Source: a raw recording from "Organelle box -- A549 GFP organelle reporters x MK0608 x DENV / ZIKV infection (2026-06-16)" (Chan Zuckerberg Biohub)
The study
Live A549 human lung adenocarcinoma cells carrying one GFP organelle marker and one mCherry virus reporter are imaged with or without dengue or Zika virus, and with MK-0608 (an inhibitor of viral genome replication) or its solvent DMSO.

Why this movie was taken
It is one of 16 fields of well D6 (Zika virus plus 30 µM MK-0608), part of a systematic collection; nobody chose it for what it shows. Comparison wells are uninfected with DMSO or drug, and Zika with DMSO. Top left: GFP-G3BP1, a stress granule marker (maximum projection, perhaps not the cells' whole depth). Top right: label-free phase, one plane. Bottom left: mCherry pAL17, a Zika translocation sensor; from general knowledge, such sensors sit in the endoplasmic reticulum and enter the nucleus once cut by the viral protease. Bottom right: merge, GFP green, mCherry magenta. Spinning-disk confocal, 0.353 µm per pixel, gamma 0.7, brightest parts can saturate. Four frames, at 0, 6, 12 and 18 h; filming began a few hours after virus addition, dose not given. Cells can move, divide or detach unseen between frames; bleaching, drift and focus are uncorrected.

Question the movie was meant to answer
In Zika-exposed cells given MK-0608, do the distributions of G3BP1 and the sensor change over 18 h, and in which cells?

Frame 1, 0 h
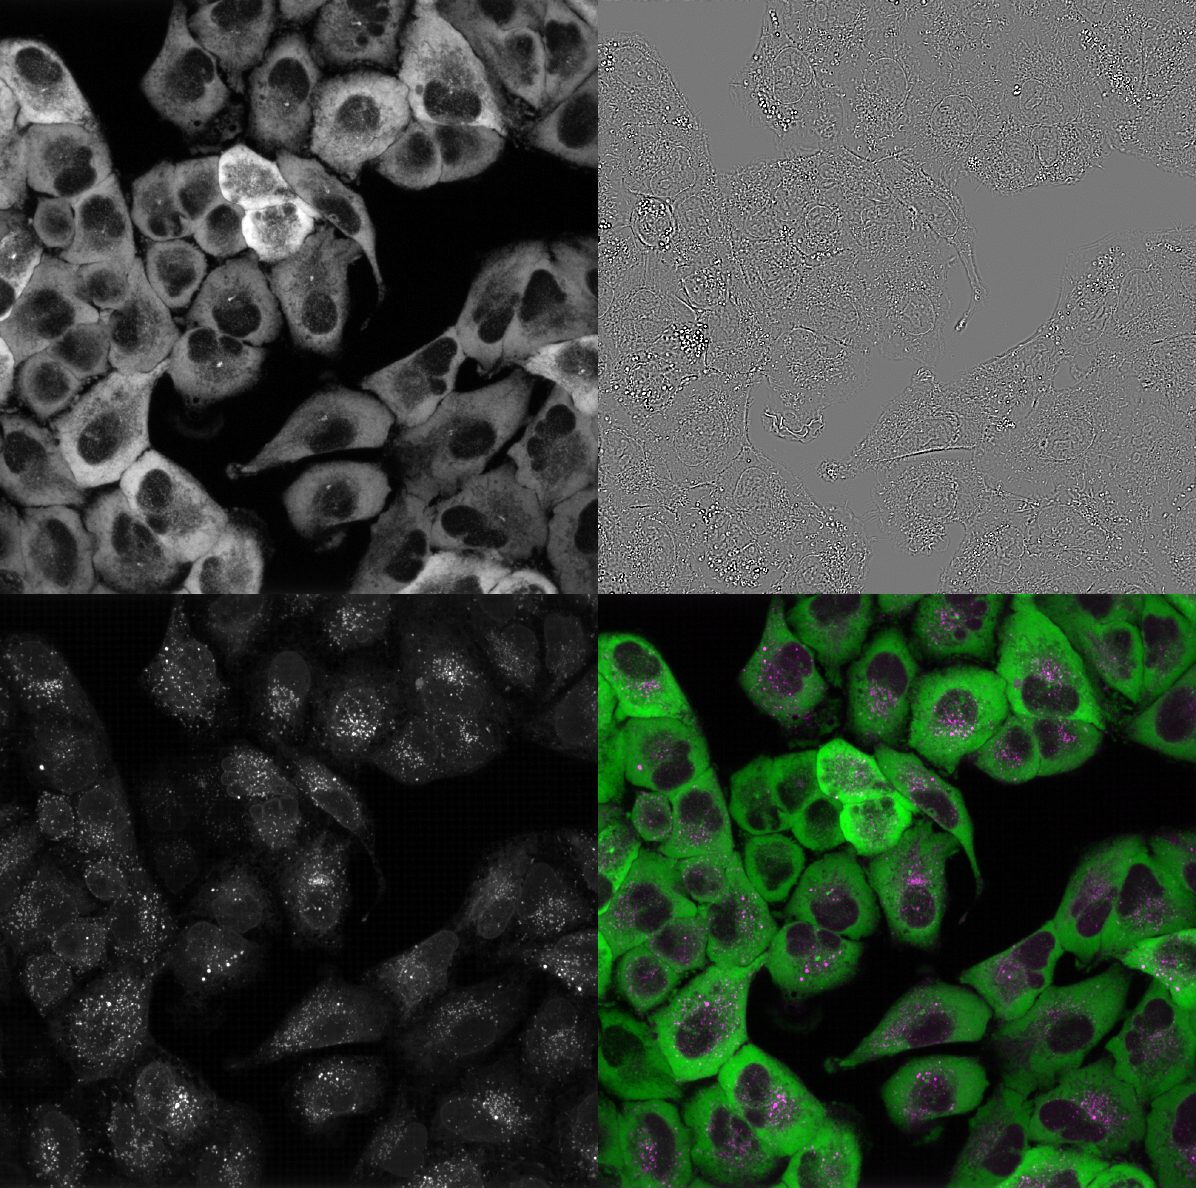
These A549 lung carcinoma cells have met Zika virus, but their G3BP1 is still dispersed. G3BP1 is an RNA-binding protein that normally stays soluble in the cytoplasm; when translation initiation stalls, it condenses with untranslated mRNA into stress granules. Zika translates its RNA genome at the endoplasmic reticulum, and its NS2B-NS3 protease should cut the sensor, freeing mCherry to enter the nucleus. MK-0608, an adenosine analogue, blocks viral RNA synthesis, so incoming genomes could be translated but hardly amplified. The experiment asks whether any cell nevertheless accumulates enough protease to move the sensor, or rearranges G3BP1.

At this first time point, GFP-G3BP1 fills the cytoplasm smoothly and is largely excluded from the nuclei, with expression differing between cells. Many cells carry one or two compact spots or short rods beside the nucleus; being so few and juxtanuclear, they are probably centrosome-associated rather than stress granules, which usually appear as many scattered foci. The sensor forms a dim lacy haze and thin nuclear rims, as expected of an endoplasmic reticulum protein continuous with the nuclear envelope. Far brighter perinuclear puncta lie over it, perhaps mCherry collecting in lysosomes; uninfected wells show the same mixture. Some nuclei hold a faint sensor haze, a baseline that later frames must exceed. The cells are spread in epithelial islands, several with lobed or multiple nuclei. Nothing here identifies which cells are infected.

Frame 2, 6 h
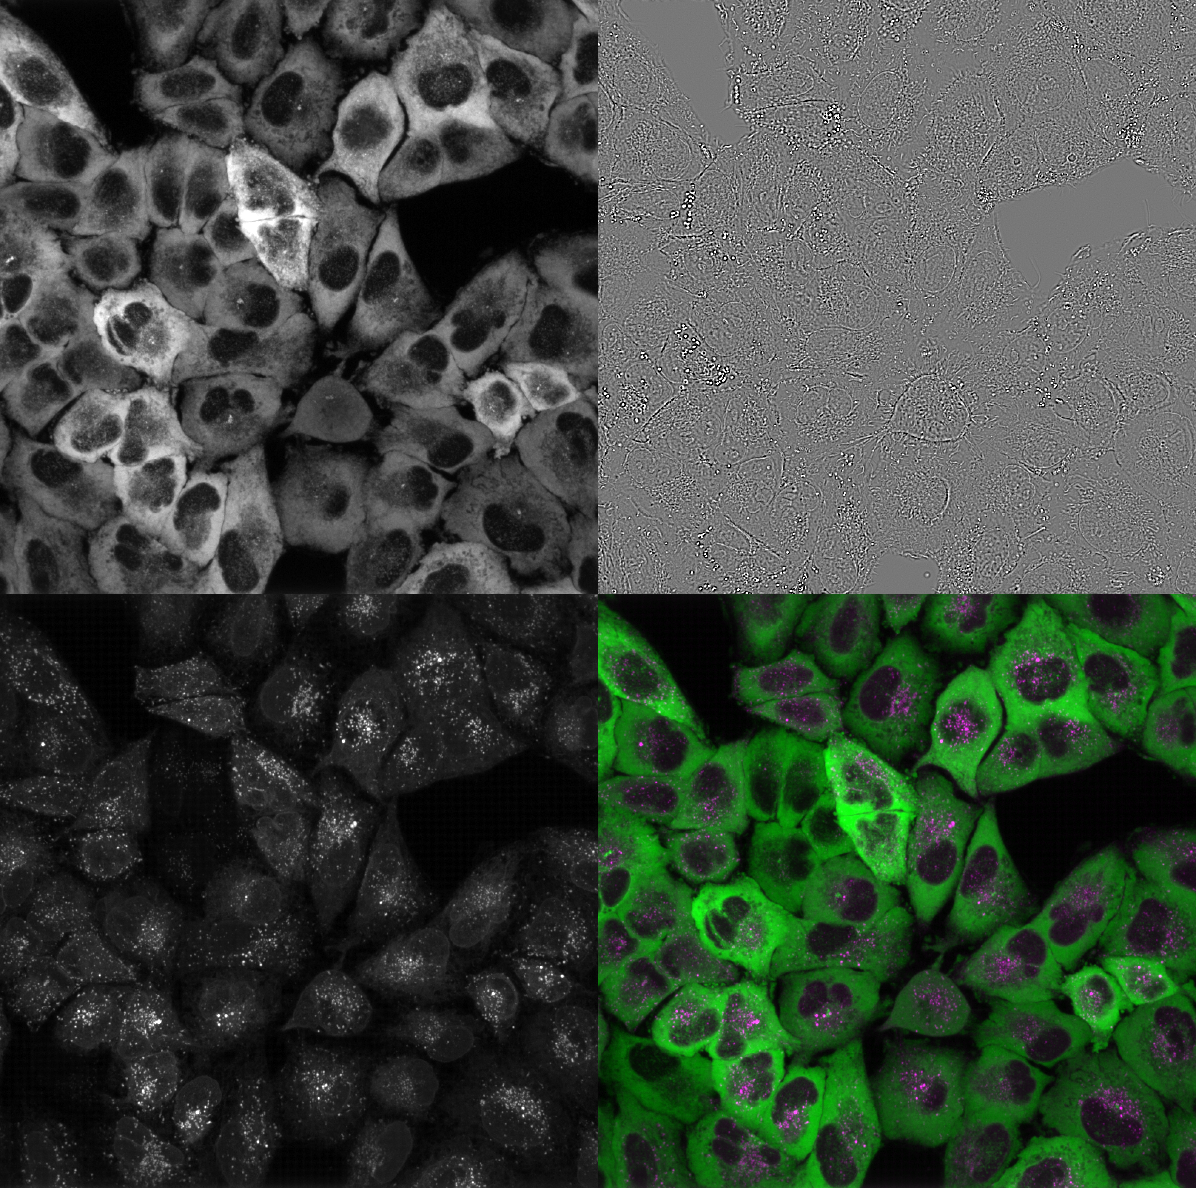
The cells are still moving and spreading, and neither readout has shifted. They have rearranged and filled much of the open space at the centre of the field, so the islands now nearly meet. Migration and spreading explain much of this; some division is likely, but cells cannot be matched securely across six hours. One cell in the former gap has become compact and domed, and its G3BP1 no longer leaves a dark nucleus. It may be entering mitosis, when nuclear envelope breakdown mixes the compartments, or it may simply be rounded, with cytoplasm lying over the nucleus.

Elsewhere G3BP1 stays smooth, with the same few juxtanuclear spots. The brightest pair looks grainy, but did so at 0 h, so this is not evidence of new stress granules. The sensor remains in perinuclear puncta, and its nuclear haze does not clearly exceed the baseline. That fits MK-0608 keeping viral protease low, but also fits uninfected cells or too early a time.

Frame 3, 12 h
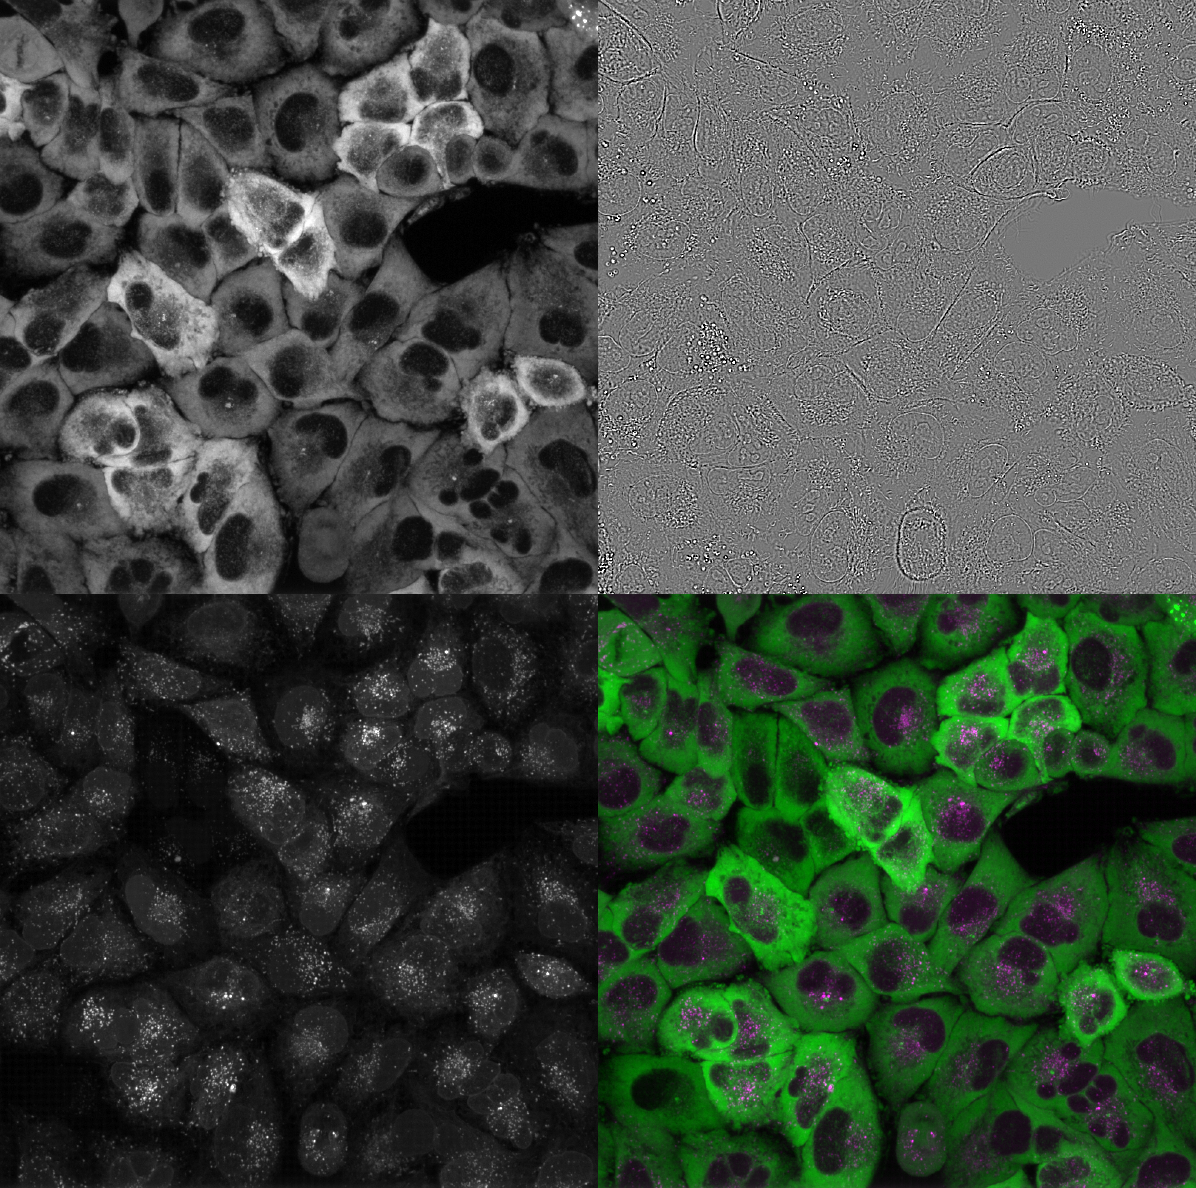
The Zika-exposed, drug-treated cells are still crowding together and dividing, and the first few may be showing a viral signature. At the field's upper-left edge, a rounded cell has a dark bar where G3BP1 is excluded, most likely a metaphase plate of condensed chromosomes with mixed cytoplasm around it. Low in the field, an elongated rounded cell has two faint bands toward opposite ends, probably chromosome sets separating in anaphase. Four smaller G3BP1-bright cells now sit beside the remaining gap, where fewer, larger ones were before; probably they are daughters, though migration could contribute. Low in the field, neighbouring cells hold several small nuclear bodies, suggesting earlier faulty mitosis; uninfected wells have such cells too, so virus is not needed.

Across most cells the sensor stays in reticulum and puncta, and the field as a whole has hardly moved from baseline. A few nuclei, however, are evenly filled while their cytoplasm is dim: a G3BP1-bright cell with a lobed nucleus is the clearest, at nearly three times its surroundings, and a small group of very weak expressers shows the same pattern faintly. This fits early sensor cleavage in scattered cells. G3BP1 remains smooth except in one cell cut off at the upper-right corner, whose cytoplasm holds several bright round foci. They are probably G3BP1 granules, though a dying cell is possible.

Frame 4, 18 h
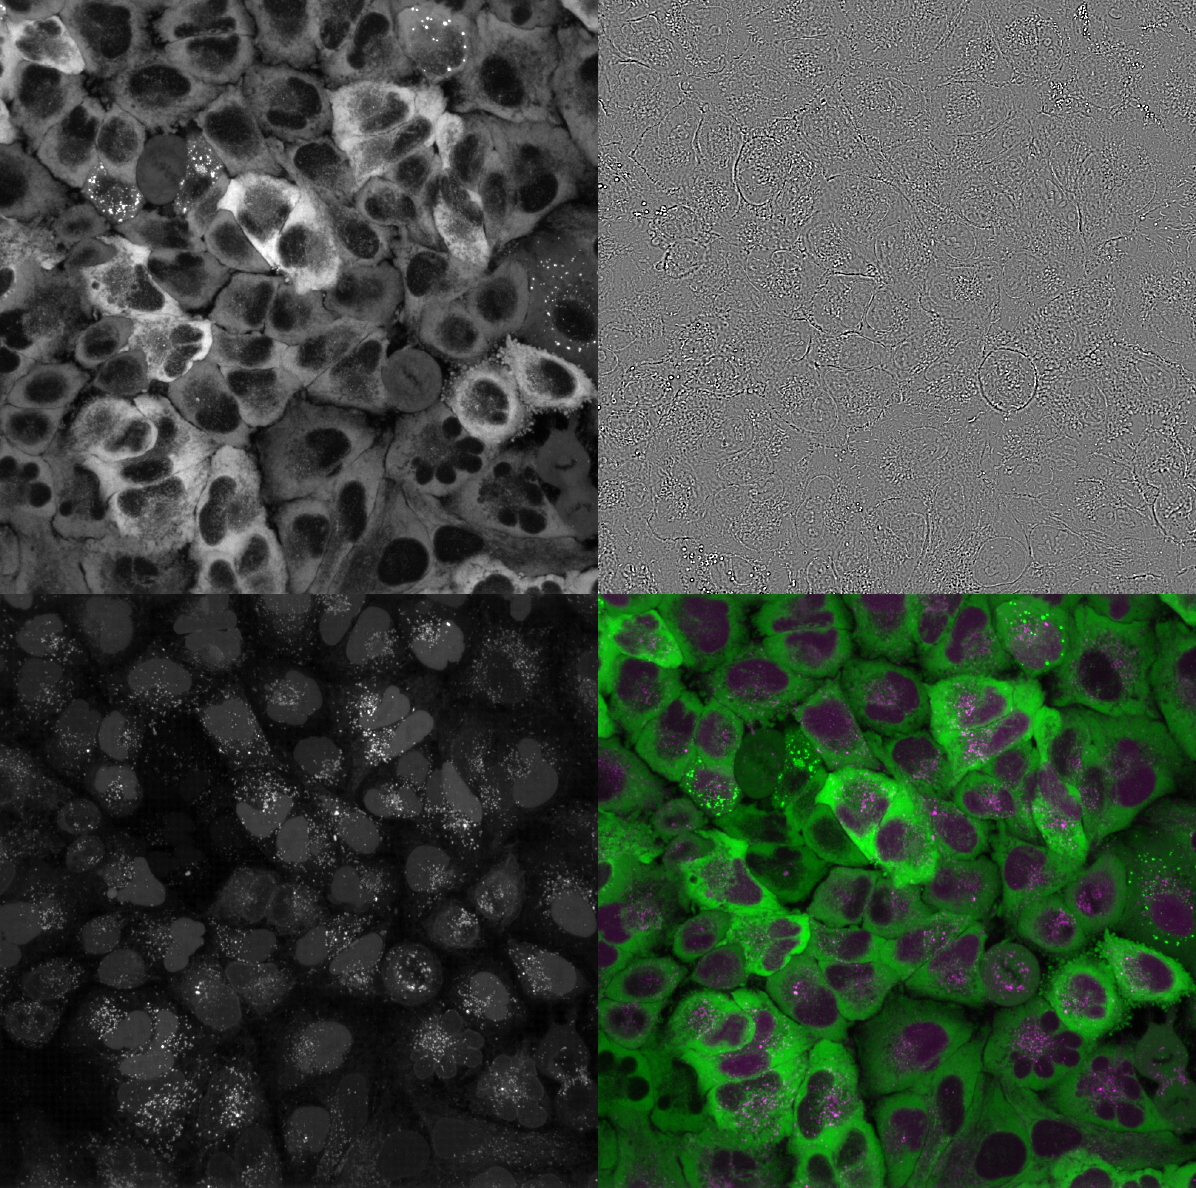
The cells have changed in both readouts. Sensor mCherry now fills many nuclei while the surrounding reticulum dims, as expected if NS2B-NS3 has cut it loose; puncta persist. Nuclear signal exceeds twice its surroundings in about 60% of measurable nuclei, against 20% at 12 h. In the uninfected fields compared, with or without drug, no such shift occurs by 18 h, so leakage or the drug alone is an unlikely cause. A vehicle-treated Zika field reaches this level by 12 h, so MK-0608 probably delays the protease by about six hours without abolishing it. The response is uneven: two cells with rosettes of small nuclei, and several ordinary ones, still have little nuclear filling.

G3BP1 has condensed into a few dozen bright cytoplasmic foci in each of four cells: two flanking a mitotic cell, one at the top and one at the right edge. They could be stress granules, from PKR stalling translation. They could also be RNase L-dependent bodies, smaller and rounder G3BP1 condensates that A549 cells form when double-stranded RNA activates RNase L [PMC7008361, PMC10830107]. All four cells have nuclear sensor, though one flanking cell expresses so little that its nucleus is only faintly filled. Most sensor-positive nuclei, however, belong to cells with smooth G3BP1, so cleavage alone does not bring on condensation.

Two rounded cells carry metaphase-like plates, a third is separating two chromosome sets across a furrow at the lower right, and cells have closed the remaining gap, so growth continues.

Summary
The sensor should report Zika protease, which is translated at the endoplasmic reticulum, by releasing mCherry into the nucleus. G3BP1 condenses into granules when translation stalls or RNA-sensing pathways act. MK-0608 should limit protease by blocking genome amplification.

At 0 h, G3BP1 was smooth and cytoplasmic apart from a few juxtanuclear spots, and the sensor lay in dim reticulum and bright perinuclear puncta with faint haze in some nuclei. By 6 h the cells had spread into much of the open space, without a clear change in either readout. By 12 h they were more crowded, two were in mitosis, and sensor evenly filled a few nuclei, though the field as a whole had hardly moved from baseline. One cell cut off at the field edge held bright G3BP1 foci, so granules had probably begun.

By 18 h sensor exceeded twice its surroundings in about 60% of measurable nuclei, while four cells had many G3BP1 foci. The layer had nearly closed and three cells were in mitosis, so neither response had stopped growth across the population.

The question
Largely answered for this field. Both distributions change, mostly between 12 and 18 h. Sensor enters nuclei in most cells, including many with lobed nuclei and even those that express little of it; two cells with rosettes of small nuclei and several others lag. G3BP1 forms foci in only four cells, all with nuclear sensor: two beside a mitotic cell, one at the top and one at the right edge. Most sensor-positive cells keep smooth G3BP1, so nuclear sensor does not predict granules.

Comparison fields support a viral cause: uninfected cells, with or without drug, show neither change by 18 h. A vehicle-treated Zika field has as much nuclear sensor by 12 h and many more granules, and a second field of the drug well matches this one. MK-0608 therefore seems to delay and weaken infection, not abolish it; its reported half-maximal concentration against Zika in Vero cells is only a few-fold below 30 µM [PMC4862633]. Only one to two fields per condition were compared, from single wells, so the size of the delay is approximate.

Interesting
1. A small group of cells expresses very little sensor in all four frames, yet at 12 and 18 h their nuclei are faintly but evenly filled, and one of them or their neighbour bears granules at 18 h. They probably are infected, and a simple brightness threshold would miss them. Scoring nuclear-to-cytoplasmic ratio, checked by staining viral NS3 or double-stranded RNA, would test it.

2. The brightest G3BP1 cells, including a pair that seems to stay together throughout, lack obvious new granules at 18 h, whereas granules form in dimmer cells. Excess G3BP1 alone therefore probably does not explain them, and uninfected cells form none. Whether they are stress granules or RNase L-dependent bodies is open: deleting PKR or RNase L, or adding emetine, which leaves RNase L-dependent bodies unaffected [PMC7008361], would separate them.

3. Two cells with rosettes of small nuclei, their sensor puncta gathered at the centre, keep sensor out of those nuclei while neighbours fill. Failed mitosis is a plausible origin, and similar nuclei in uninfected wells show that virus is not required. They may simply be uninfected or slower, since many lobed nuclei elsewhere do fill, including in the vehicle-treated Zika field. Viral NS3 staining in such cells, with a lamin and DNA label, would tell.

